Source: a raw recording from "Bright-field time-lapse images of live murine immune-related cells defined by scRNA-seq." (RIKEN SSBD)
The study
The depositors filmed single live mouse cells, then isolated them with an automated cell picker and profiled them by single-cell RNA sequencing, which assigned each cell's type. One set covers three cell lines (T cell, leukemia, hematopoietic progenitor), the other primary blood mononuclear cells.

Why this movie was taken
It is one of many recordings in a collection pairing live bright-field images with sequencing-defined cell types, and was not chosen for any event. This cell was assigned to the hematopoietic progenitor line; the three lines were imaged as a mixture (inferred from the file name). Greyscale transmitted light, Nikon Ti2-E inverted microscope, 20x objective, one focal plane. There is no reporter: brightness is optical contrast and depends on focus. Single panel, 30 frames, 1 min apart, 0 to 29 min. The field is 32 x 32 µm, enlarged 4x (bicubic) to 0.08 µm per pixel, with fixed contrast and no frames dropped or averaged. The crop appears re-centred on the cell in each frame (inferred), so travel across the dish cannot be read. No treatment or stimulus is recorded; medium, temperature and substrate are unknown.

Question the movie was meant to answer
What do the cell's outline, size and internal bright-field texture look like, and do they change over 29 min?

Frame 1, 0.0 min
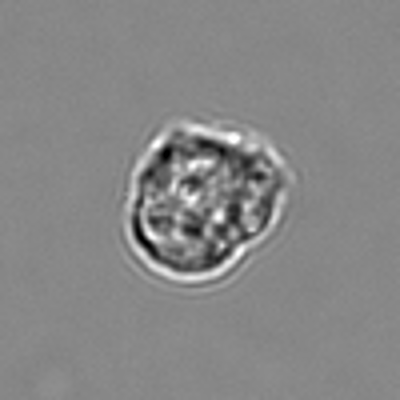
This is a single mouse hematopoietic progenitor, a suspension-type blood precursor that was later typed by single-cell sequencing. Cells of this kind typically carry a large nucleus in a modest rim of cytoplasm holding mitochondria, vesicles and sometimes granules. Beneath the membrane, an actin-myosin cortex under tension pulls the cell toward a sphere. Where actin polymerises against the membrane, or the cortex weakens or detaches, the surface bulges into ruffles, lobes or blebs. With no stimulus recorded, the movie probes how much the cell reshapes its surface and rearranges its contents on its own over half an hour.

At the start the cell is intact, about 12 by 14 µm, and not fully round. One side follows a smooth arc, as expected of a cortex under even tension, while the opposite side is flattened and angular, and a shallow notch sets off a broad shoulder. That asymmetry suggests local protrusion or uneven cortical tension, though one frame cannot show whether the shoulder is growing, retracting or static. The interior is coarsely mottled, probably from organelles and vesicles bending light above and below the focal plane; no nuclear border can be identified. The continuous edge and textured contents suggest a living cell, without proving viability.

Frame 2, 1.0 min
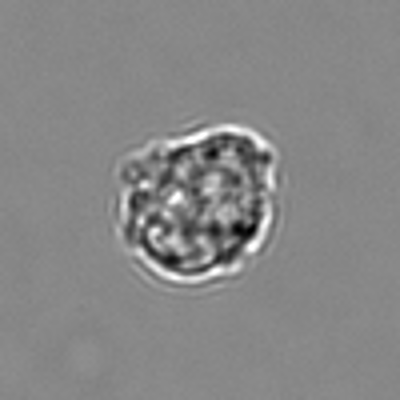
The cell is actively remodelling its surface, and quickly: within one minute the broad shoulder no longer stands out, and the flattened, angular side now carries a rounded bulge. On the flank opposite the former shoulder, a low, faint-edged lobe a few micrometres wide now extends beyond the cell body. Its weak contrast suggests a thin ruffle or lamella, probably pushed out by actin polymerisation, though a bleb cannot be excluded. The outline stays near 12 by 14 µm with no change in its area, so the cell is redistributing membrane and cytoplasm, with no obvious swelling or shrinkage.

The cell is also moving: against the stationary background grain it has travelled about 3.4 µm in this minute. It could be crawling, or be carried along while loosely attached. The mottled contents have rearranged so thoroughly that individual granules cannot be matched between frames. Cytoplasm displaced by a changing cortex could do this, but so could rolling as the cell travels, or a small focus shift. Rolling could also bring an existing lobe into profile, so new growth is likely but not proven. The smooth arc persists on one side, which argues against a complete tumble.

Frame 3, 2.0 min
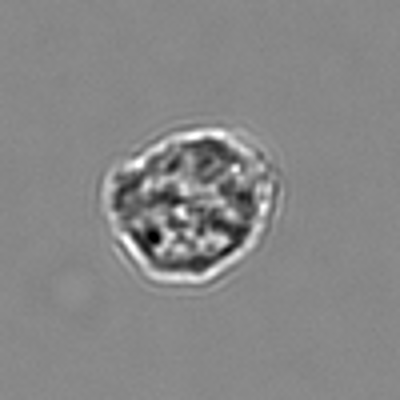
The cell keeps remodelling its cortex, and now around most of its perimeter, while travelling another 5 µm against the fixed background. The faint lobe no longer stands apart: that flank has become a broader shoulder with dark, textured contents running into the cell body. Cytoplasm probably flowed into the protrusion, although the lobe could have retracted while the body shifted. On the opposite flank, the rounded bulge has flattened and the edge is now weak and broken, perhaps a new thin ruffle tilted out of focus.

The formerly smooth arc has become straight facets meeting at blunt corners. Pressure-driven blebs usually round up, so facets fit better with uneven actin support or a cortex stretched between protrusions or contacts. Losing that arc weakens my earlier argument against a complete tumble, and a loosely held cell covering nearly half its own width in a minute could well have turned. A compact dark body about 1 µm across now lies near the faceted edge, possibly a granule or vesicle brought into focus. At about 12 by 14 µm, the cell shows no clear size change.

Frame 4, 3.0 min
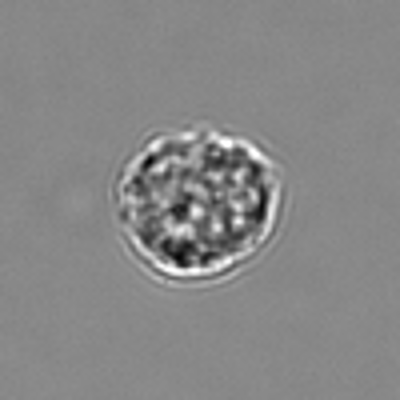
The cell has drawn back toward a rounder form, as expected when cortical tension regains ground over local protrusion. The straight facets and blunt corners have relaxed into a smoother curve within a minute. The shoulder that followed the faint lobe has been absorbed into the body, leaving a weak, beaded edge, possibly folded membrane or small ruffles. The opposite flank, whose edge was broken, now has a continuous border ending at a slight corner. In the same minute the cell travelled about 7 µm, more than half its width, so no long-lived contact can have held those facets. Transient actin support is the likelier cause, though a cell rolling that far would also present a different profile.

The outline is slightly more compact, about 12 by 13 µm, but retracted protrusions or focus could explain that without volume loss. The compact dark body can no longer be identified; a broader dark patch near the margin may include it or be different material. The finely mottled interior still shows no nuclear border.

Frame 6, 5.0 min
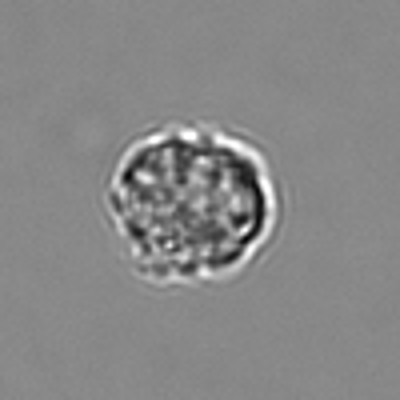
The progenitor alternates between angular and rounded states within a minute or two, so the rounding at 3 min was only a brief phase. By 4 min the cell had straight facets again, a blunt point on one flank and a tiny projection, about 1 µm long, on the other. By 5 min both had gone, and the pointed flank had become a smooth, continuous arc. The projection could have been an actin microspike or a membrane fold seen edge-on. Such turnover fits transient actin support giving way to cortical tension, although rolling could also swap profiles.

The margin that was smooth at 3 min behaves differently: its edge became weak and beaded by 4 min, and by 5 min part of it forms a low shoulder with a faint border. Lasting across two frames, this is probably a ruffle or shallow lobe being extended, but an edge tilted out of focus is possible. Width stays near 13 µm, with no clear volume change. The mottled contents again cannot be matched between frames.

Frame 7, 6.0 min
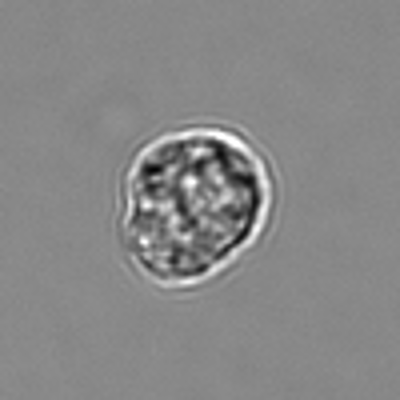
The progenitor has consolidated its uneven outline into a smoother, slightly elongated form, probably as cortical tension drew in small folds while one broad bulge persisted. The low shoulder with the faint border now forms a blunt, rounded end with a sharp edge and mottled contents reaching into it. Cytoplasm may therefore have filled an actin-driven lobe, or the body may have shifted toward it; a bleb remains possible. The beaded margin there and the broken edge on the opposite side have both become continuous.

One flank of the rounded end has straightened, while the other carries a shallow notch beside a short stretch of weak border. The notch could mark a locally contracted cortex or the junction between lobe and body. The cell now measures about 11 by 13 µm; narrowing across the body fits a shape change, without proving volume loss. Coarser internal contrast and the crisper rim could partly reflect focus, and rolling is still not excluded.

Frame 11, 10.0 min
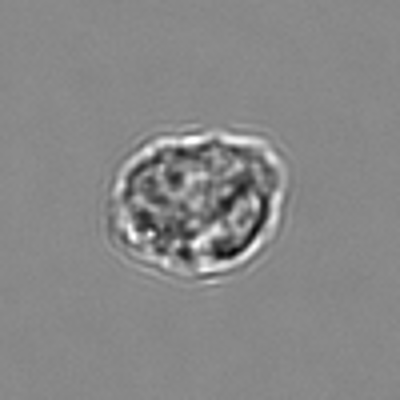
The progenitor went through a full cycle of elongation, rounding and re-elongation, so the smoother form at 6 min was only a pause. By 7 min the blunt end had pushed out further, leaving a cell about 15 µm long with concave flanks, probably because cortex contracted around the middle while cytoplasm moved into the end. By 8 min it had shortened into an angular dome with a small side projection, and by 9 min it was nearly round, about 12 µm across, with scalloped lobes or folds at the margin. Its profile was then at its smallest so far, and retraction could leave such excess membrane folded.

At 10 min the cell is an oval of about 14 by 11.5 µm, its long axis turned by about 45° from that at 7 min. Against the background the cell kept travelling, at roughly 4–6 µm per minute. At 7 min it was stretched along its path, as a crawling cell might be, but at 10 min its long axis lay well off that path. Either protrusion follows no fixed front, or a cell carried along was rolling. At 9 min a finely mottled central region, roughly 7 µm wide, stood apart from a coarser rim. It may be the nucleus, but overlapping lobes could look similar. The changing proportions show no clear volume trend.

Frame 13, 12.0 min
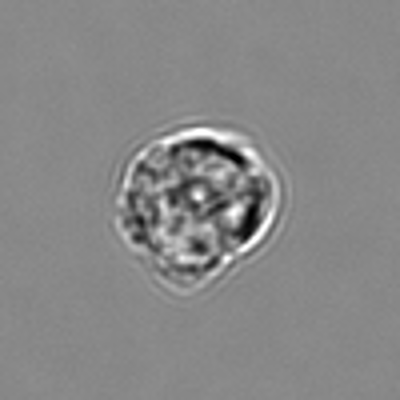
The progenitor has given up its oval form and put out a new protrusion, so the 10 min axis was as short-lived as the one at 7 min. At 11 min the cell had lengthened to about 15 by 12 µm, and one end carried a rounded lobe about 3 µm wide, set off by notches where the cortex may have contracted. By 12 min that lobe had merged into a broad curve, and a blunt-pointed cap had appeared on a neighbouring flank, leaving the cell about 13 µm across both ways.

The cap has a faint edge and little texture beyond a dark curved band, suggesting thin cytoplasm in front of the organelle-filled body. Its pointed tip favours actin-driven extension over a pressure-rounded bleb, but does not exclude one. The cap also points roughly the way the cell moved against the background, about 2.7 µm in the last minute, as a leading protrusion would, though one instance could be chance. The flank opposite the cap kept a thick, high-contrast margin through both minutes, which weakens the case for a complete tumble. A bright spot near the centre may be a vesicle, or a focus effect.

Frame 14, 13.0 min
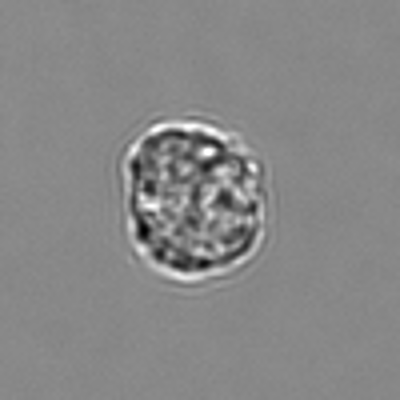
The progenitor has pulled in or filled its pointed cap within a minute and returned to a compact, blunt-sided form, about 11 by 13 µm. Where the cap had a faint edge and little texture, the margin is now a smooth, rounded arc with dark, mottled contents right behind it. Cortical tension probably overtook short-lived actin support, although cytoplasm could instead have advanced into the cap as it shortened. The smaller profile does not establish volume loss, because the cell may have thickened out of plane.

Remodelling has shifted to the flank roughly opposite the cap, where a notch now interrupts the rim. Faint material sits outside it, a dark line runs inward, and the neighbouring edge is weak and beaded. This fits membrane folding between two lobes, or small ruffles. Losing the thick margin there weakens my earlier argument against a tumble. A bright spot now lies beside the notch, but cannot be matched confidently to the earlier central one.

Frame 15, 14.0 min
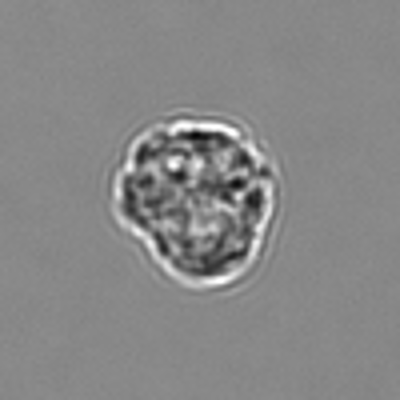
The progenitor has spread again from its compact form, probably as cytoplasm was pushed into new bulges on both long flanks. It has widened from about 11 to 12.6 µm and lengthened from about 13 to nearly 14 µm, so its profile has grown by roughly 15%. One formerly straight flank now carries a rounded shoulder with dark contents right up to its sharp edge, so this is a filled lobe rather than a thin ruffle; either actin protrusion or pressure-driven bulging could have made it. Between that shoulder and a narrowed, blunt end, the rounded arc where the cap was drawn in has straightened and dipped slightly, perhaps from local cortical contraction.

The notched flank has partly smoothed: its beaded edge is now a firmer bulge, but a small indentation with faint outside material remains, so the fold probably closed only in part. The quick rebound in profile favours shape change over volume loss at 13 min, with height traded for width. A bright spot lies nearly 3 µm from the earlier one. The cell also travelled about 6 µm in this minute, so rolling, a displaced vesicle or a different structure could each explain it.

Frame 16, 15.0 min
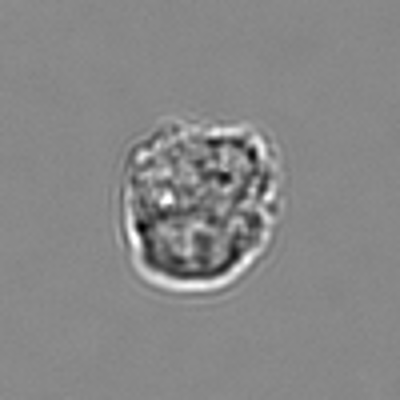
The progenitor has sorted its surface into two unlike halves: one end is drawn into a smooth, taut arc while the opposite side ruffles or folds. The filled shoulder and the dip beside it have vanished within a minute, and the narrowed end is now broad and evenly rounded, probably because cortical tension pulled the shoulder in and displaced cytoplasm filled the end. At the other side, the sharp margin has partly broken into a weak, beaded edge with faint, thin material beyond it, which fits small actin ruffles.

The notched flank has not gone on smoothing: dark lines and faint outside material now spread along it, suggesting a deeper or overlapping fold. This resembles brief front–rear polarity, and the cell did travel nearly 8 µm against the background in this minute, with the smooth arc leading and the ruffled side behind. In crawling leukocytes, actin is instead concentrated at the leading edge, with a uropod behind (PMC2794375), so this arrangement is not the usual crawling one. Tension drawing in a front, or a loosely held cell being carried and rolled, could also give it. The bright spot again lies about 3 µm away, with its identity uncertain. At roughly 12 by 13.5 µm, the cell shows no clear size change.

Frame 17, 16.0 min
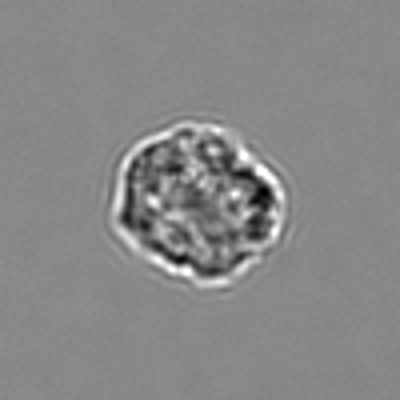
The progenitor has lost its two-sided organisation within a minute, so the resemblance to front–rear polarity at 15 min was fleeting. The ruffled or folded side now has a mostly continuous rim, probably because cortical tension drew in thin ruffles or flattened folds, although a change of tilt or focus could also sharpen that edge.

The taut arc opposite has broken up into a straight facet and a low lobe about 5 µm wide, with a notch on either side. The cortex may have contracted at the notches while cytoplasm bulged between them. The formerly notched flank has become a rounded lobe packed with dark material, perhaps clustered organelles or thicker cytoplasm. With both halves changing together, rolling remains a serious alternative.

Several bright spots about 1 µm across are now visible, so the single spot followed earlier may have been different vesicles coming into focus. At roughly 13 µm across, the cell shows no clear size change.

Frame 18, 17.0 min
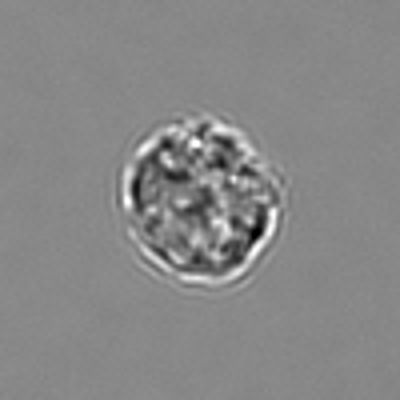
The progenitor has recovered a two-sided form much like that at 15 min, so I called that organisation fleeting too soon; it may persist beneath brief disruptions, or simply have recurred. The low lobe and its two notches have been absorbed into a smooth, taut arc, as expected if cortical tension evened out that side. The dark-filled lobe beside them has also drawn in, leaving a smaller dark patch against the rim, so its contents have probably been redistributed.

The opposite side has lost its mostly continuous rim. Its edge is now weak and beaded, with small dark and bright patches behind it, which fits ruffles or folds of membrane left as the lobes retracted. Tilt or focus could also soften one side, and rolling could present a different surface, so this is not proof of front–rear polarity. The cell is rounder, about 12.5 by 13.5 µm, and slightly narrower, without clear evidence of volume loss.

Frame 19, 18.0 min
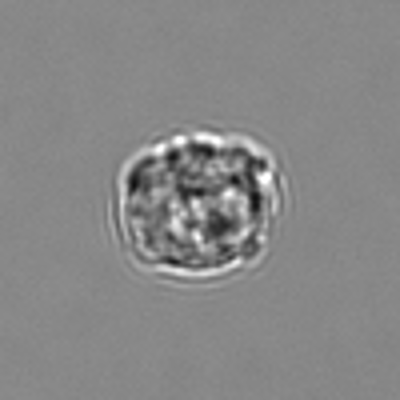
The progenitor has shortened by about 1.5 µm along the axis from its ruffled side to its taut arc, becoming a boxy oval of about 12 by 13.5 µm. The ruffled side changed most: its weak edge and underlying patches have become a firm, scalloped rim, probably because the cortex tightened and gathered loose membrane into small folds. The arc opposite has flattened between two blunt corners, so the two-sided form at 17 min has again lasted about a minute. Its return then looks more like recurrence than a stable polarity beneath brief disruptions.

Surface activity now lies on one flank between these sides, where a dark line runs inside a faint outer border and a small lobe about 2 µm wide bulges at the adjoining corner. This fits a thin ruffle or overlapping fold beside a small protrusion, although a bleb, tilt or rolling could look similar. The flattening does not show volume loss, since the cell lengthened slightly across this axis and may have thickened out of plane.

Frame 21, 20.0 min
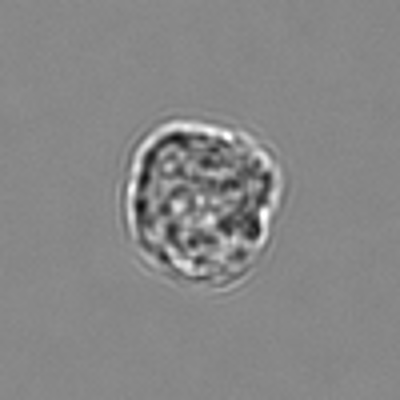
The progenitor has swapped its smooth and irregular sides, so the two-sided form is not tied to one direction in view. At 19 min the scalloped side carried a small knob, about 1–1.5 µm tall with a dark spot inside, while the opposite side had rounded into a thick, taut arc. The knob sat on the trailing side as the cell travelled about 7 µm per minute against the background. It could have been a short actin-driven protrusion, a small bleb, a retraction remnant or a membrane fold seen edge-on.

By 20 min it is gone, and that side has a smooth, firm rim backed by a dark band, probably because cortical tension drew the knob in. The former taut arc now has a weak border with bright patches just inside, which suggests a thin or folded margin, and an adjoining flank is notched beside dark contents. At this speed a cell of this size rolling without slipping would turn by about 60° each minute, so much of the exchange could be rotation and not remodelling; focus changes could also alter edge sharpness. The cell measures about 12 by 13 µm, with no clear volume change.

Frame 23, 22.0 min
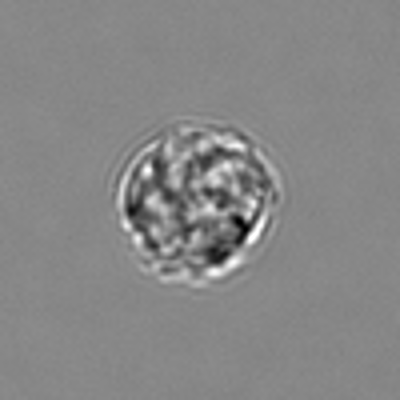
The progenitor passed through a faceted form into a nearly round outline, with loose or folded margins like those of the round profile at 9 min. Rounding here gathers membrane into folds instead of smoothing it away, although the round body at 19 min kept a taut arc along part of its edge. At 21 min cortical tension had probably closed the notch into a firm, straight flank. The weak-edged side had tightened into a straight facet ending in a tiny tip, while the formerly firm side had begun to scallop.

By 22 min the facets and tip are gone and the cell is about 12 by 13 µm. Its rim is broken into short arcs, with faint borders outside them and a dark line running inward at one break, which fits overlapping folds or thin ruffles. Two dark patches now sit beneath a thick stretch of rim on the once-notched flank; they may be clustered organelles or thicker cytoplasm, but are absent at 21 min. Coarser internal contrast may partly reflect focus, and rolling remains possible. The profile area has not grown, so there is no sign of swelling.

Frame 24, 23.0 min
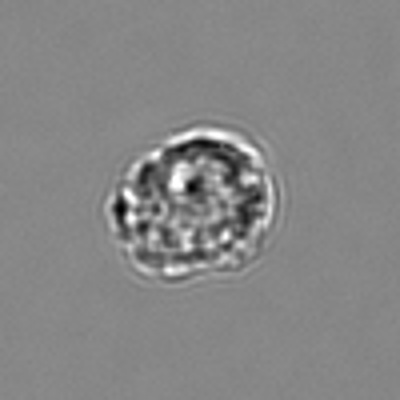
The progenitor has tightened most of its folded margin within a minute, flattening from a near circle to about 13.5 by 11.5 µm while one end pushes out a small lobe. The rim that was broken into short arcs is now a thick, continuous curve backed by a dark band, probably because cortical tension drew in the overlapping folds. The lobe, about 4 µm wide at its base, holds a compact dark body between bright spots, perhaps organelles or vesicles carried in with cytoplasm; a bleb or a fold seen edge-on could look similar.

The flank that had the thick rim and two dark patches now has a weak edge, faint thin material and a shallow dip, so firm and loose margins have again traded places, and rolling could explain this too. A finely mottled central area, partly bordered by dark curves, recalls the possible nucleus at 9 min, but no complete border is visible. The profile area is nearly unchanged, so this is a change of shape and not of size.

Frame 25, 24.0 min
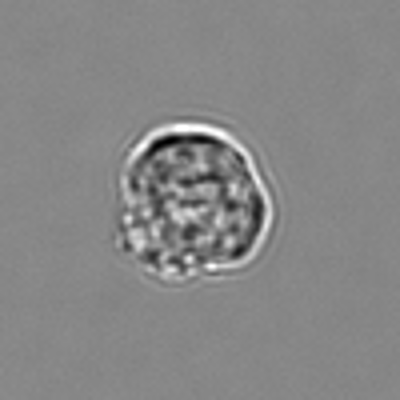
The progenitor has again split its surface into two unlike halves, more sharply than at 15 or 17 min. A smooth, firm rim now sweeps around more than half of the perimeter, taking in the flank that had thin material and a shallow dip a minute ago. Cortical tension probably drew that loose margin taut, leaving one slightly flattened stretch between two rounded arcs.

The lobe with the compact dark body is gone. That flank and its neighbour have broken into a beaded edge with bright and dark spots about 0.5–1 µm across, which fits small ruffles, blebs or folded membrane left as the lobe retracted. The firm rim ends abruptly at a small step, perhaps a fold where the two regions meet. Tilt or rolling could also produce this contrast, so front–rear polarity remains unproven.

The partly bordered central area can no longer be traced, which weakens its reading as the nucleus. At roughly 12 by 12.5 µm, the cell is rounder, without clear volume change.

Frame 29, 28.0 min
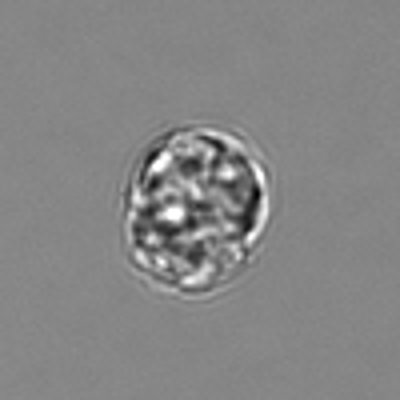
The progenitor has run through another round of folding and tightening, ending as an oval of about 11.5 by 13.5 µm. By 25 min the long firm rim had scalloped around most of the perimeter, so the two-sided form was again brief. At 26 min notches faced each other across an angular body, perhaps local cortical contraction between two lobes; they were gone a minute later, which argues against division. The cell then narrowed to about 11 µm, with one straight, taut flank opposite a weak, thin margin, before its corners rounded off by 28 min.

A bright patch lies within about 1–1.5 µm of the same place from 26 to 28 min, and a firm rim persists on the same flank over the last minute. The cell contains so many bright spots that such a match is expected by chance, so only the rim offers weak evidence against a complete tumble. A finely mottled, partly bordered area at 27 min revives the possible nucleus, but is lost by 28 min as the contents become coarser, perhaps partly through focus. The narrower profile does not establish volume loss.

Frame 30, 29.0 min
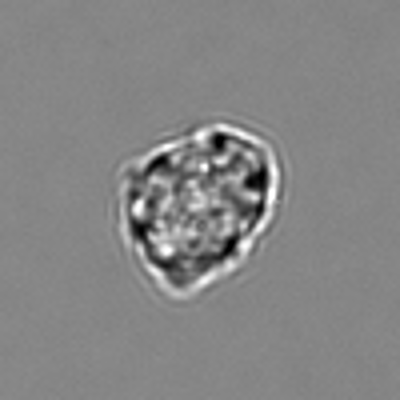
The progenitor ends the recording angular again: within a minute its rounded oval has become a faceted body tapering to a blunt point. Behind the tip, a cap about 2–3 µm deep has little texture and is set off by a dark curved band, much like the cap at 12 min. This fits a thin, actin-supported protrusion ahead of the organelle-filled body. A small step with a faint edge at another corner may be a ruffle or fold.

The beaded margin has become an almost continuous rim, suggesting loose membrane was drawn taut between corners, although a focus change could sharpen it too. A finely mottled centre about 8 µm wide, ringed by dark patches, again suggests the nucleus, still without a complete border. The internal bright patches cannot be matched to those a minute earlier, so rolling remains possible.

At about 12.5 by 14 µm, the cell is broader than a minute ago but near its starting size. Over 29 min it reshaped repeatedly without dividing; its profile area stayed within about 10% of its mean and showed no sustained trend.

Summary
This hematopoietic progenitor behaves as a soft cell whose surface is probably set by a contest between a contractile actin-myosin cortex, which rounds it, and local actin protrusion or pressure-driven bulging, which deforms it. Neither prevailed for more than a minute or two. The cell extended a faint lobe at 1 min, became faceted at 2 and 4 min, and was smoother by 6 min. It stretched to about 15 µm at 7 and 11 min, was nearly round with folded margins at 9 min, and elongated along another axis at 10 min. A thin cap appeared at 12 min and was gone by 13 min. A smooth side opposed a ruffled or folded one at 15, 17 and 24 min, and the firm and loose sides exchanged places between 19 and 20 min. Facing notches at 26 min vanished without division. The cell ended angular, with another thin cap.

The cell also travelled. Against the stationary background it covered about 77 µm in the first 20 min, at 1.6–7.8 µm per minute and along a nearly straight path; its later path is less certain. So straight a path with no lasting front suggests that flow or tilt may have carried a loosely attached cell, probably rolling it, although crawling is not excluded.

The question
The movie answers this partly. The outline is clear: a single, uneven body that changes every minute between rounded, faceted, lobed and elongated forms (compare 0, 6, 15, 20 and 29 min). Size is reasonably clear in profile: usually 11–14 µm across, briefly about 15 µm long, with an area that stayed within about 10% of its mean and showed no sustained trend. Volume cannot be judged without cell height. The texture is consistently mottled, but its spots rearrange so fully that neighbouring frames match no better than frames 8 min apart. In the same dataset, a leukemia cell that stayed in place kept its outline and texture from minute to minute, so the imaging alone does not scramble them. A progenitor that stayed in place still changed shape every minute but kept more of its texture. That suggests reshaping is real in this line, while travel and rolling add to the rearrangement here. One focal plane and 1 min intervals cannot fully separate them.

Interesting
1. The smooth–ruffled asymmetry recurs at 15, 17 and 24 min with no fixed relation to travel: the smooth side led at 15 min but trailed at 20 min. This could be unstable spontaneous polarity, but a rolling cell would show the same. Confidence is low. Imaging F-actin and myosin in 3D every few seconds, with uncropped tracking of cells and inert beads, would separate crawling from drift.

2. Textureless caps behind a dark band appear at 12 and 29 min. They could be actin-filled protrusions that exclude organelles, or blebs before cytoplasm fills them. In other cells blebs grow in 10–30 s and retract over 1–2 min (PMC4632591), so the sampling here would miss most of that cycle. Membrane and actin labels, with Arp2/3 or myosin inhibition, would separate these.

3. The round profile at 9 min, the smallest in the movie, and the nearly round one at 22 min carry folded margins, so the cell may store surplus membrane in folds that supply later protrusions. Unspread neutrophils hold such a reserve in surface wrinkles (PMC5575107). Confidence is low to moderate. Membrane dye with volumetric imaging, or electron microscopy of fixed cells, could measure folds; mild hypotonic swelling would test whether they unfold.

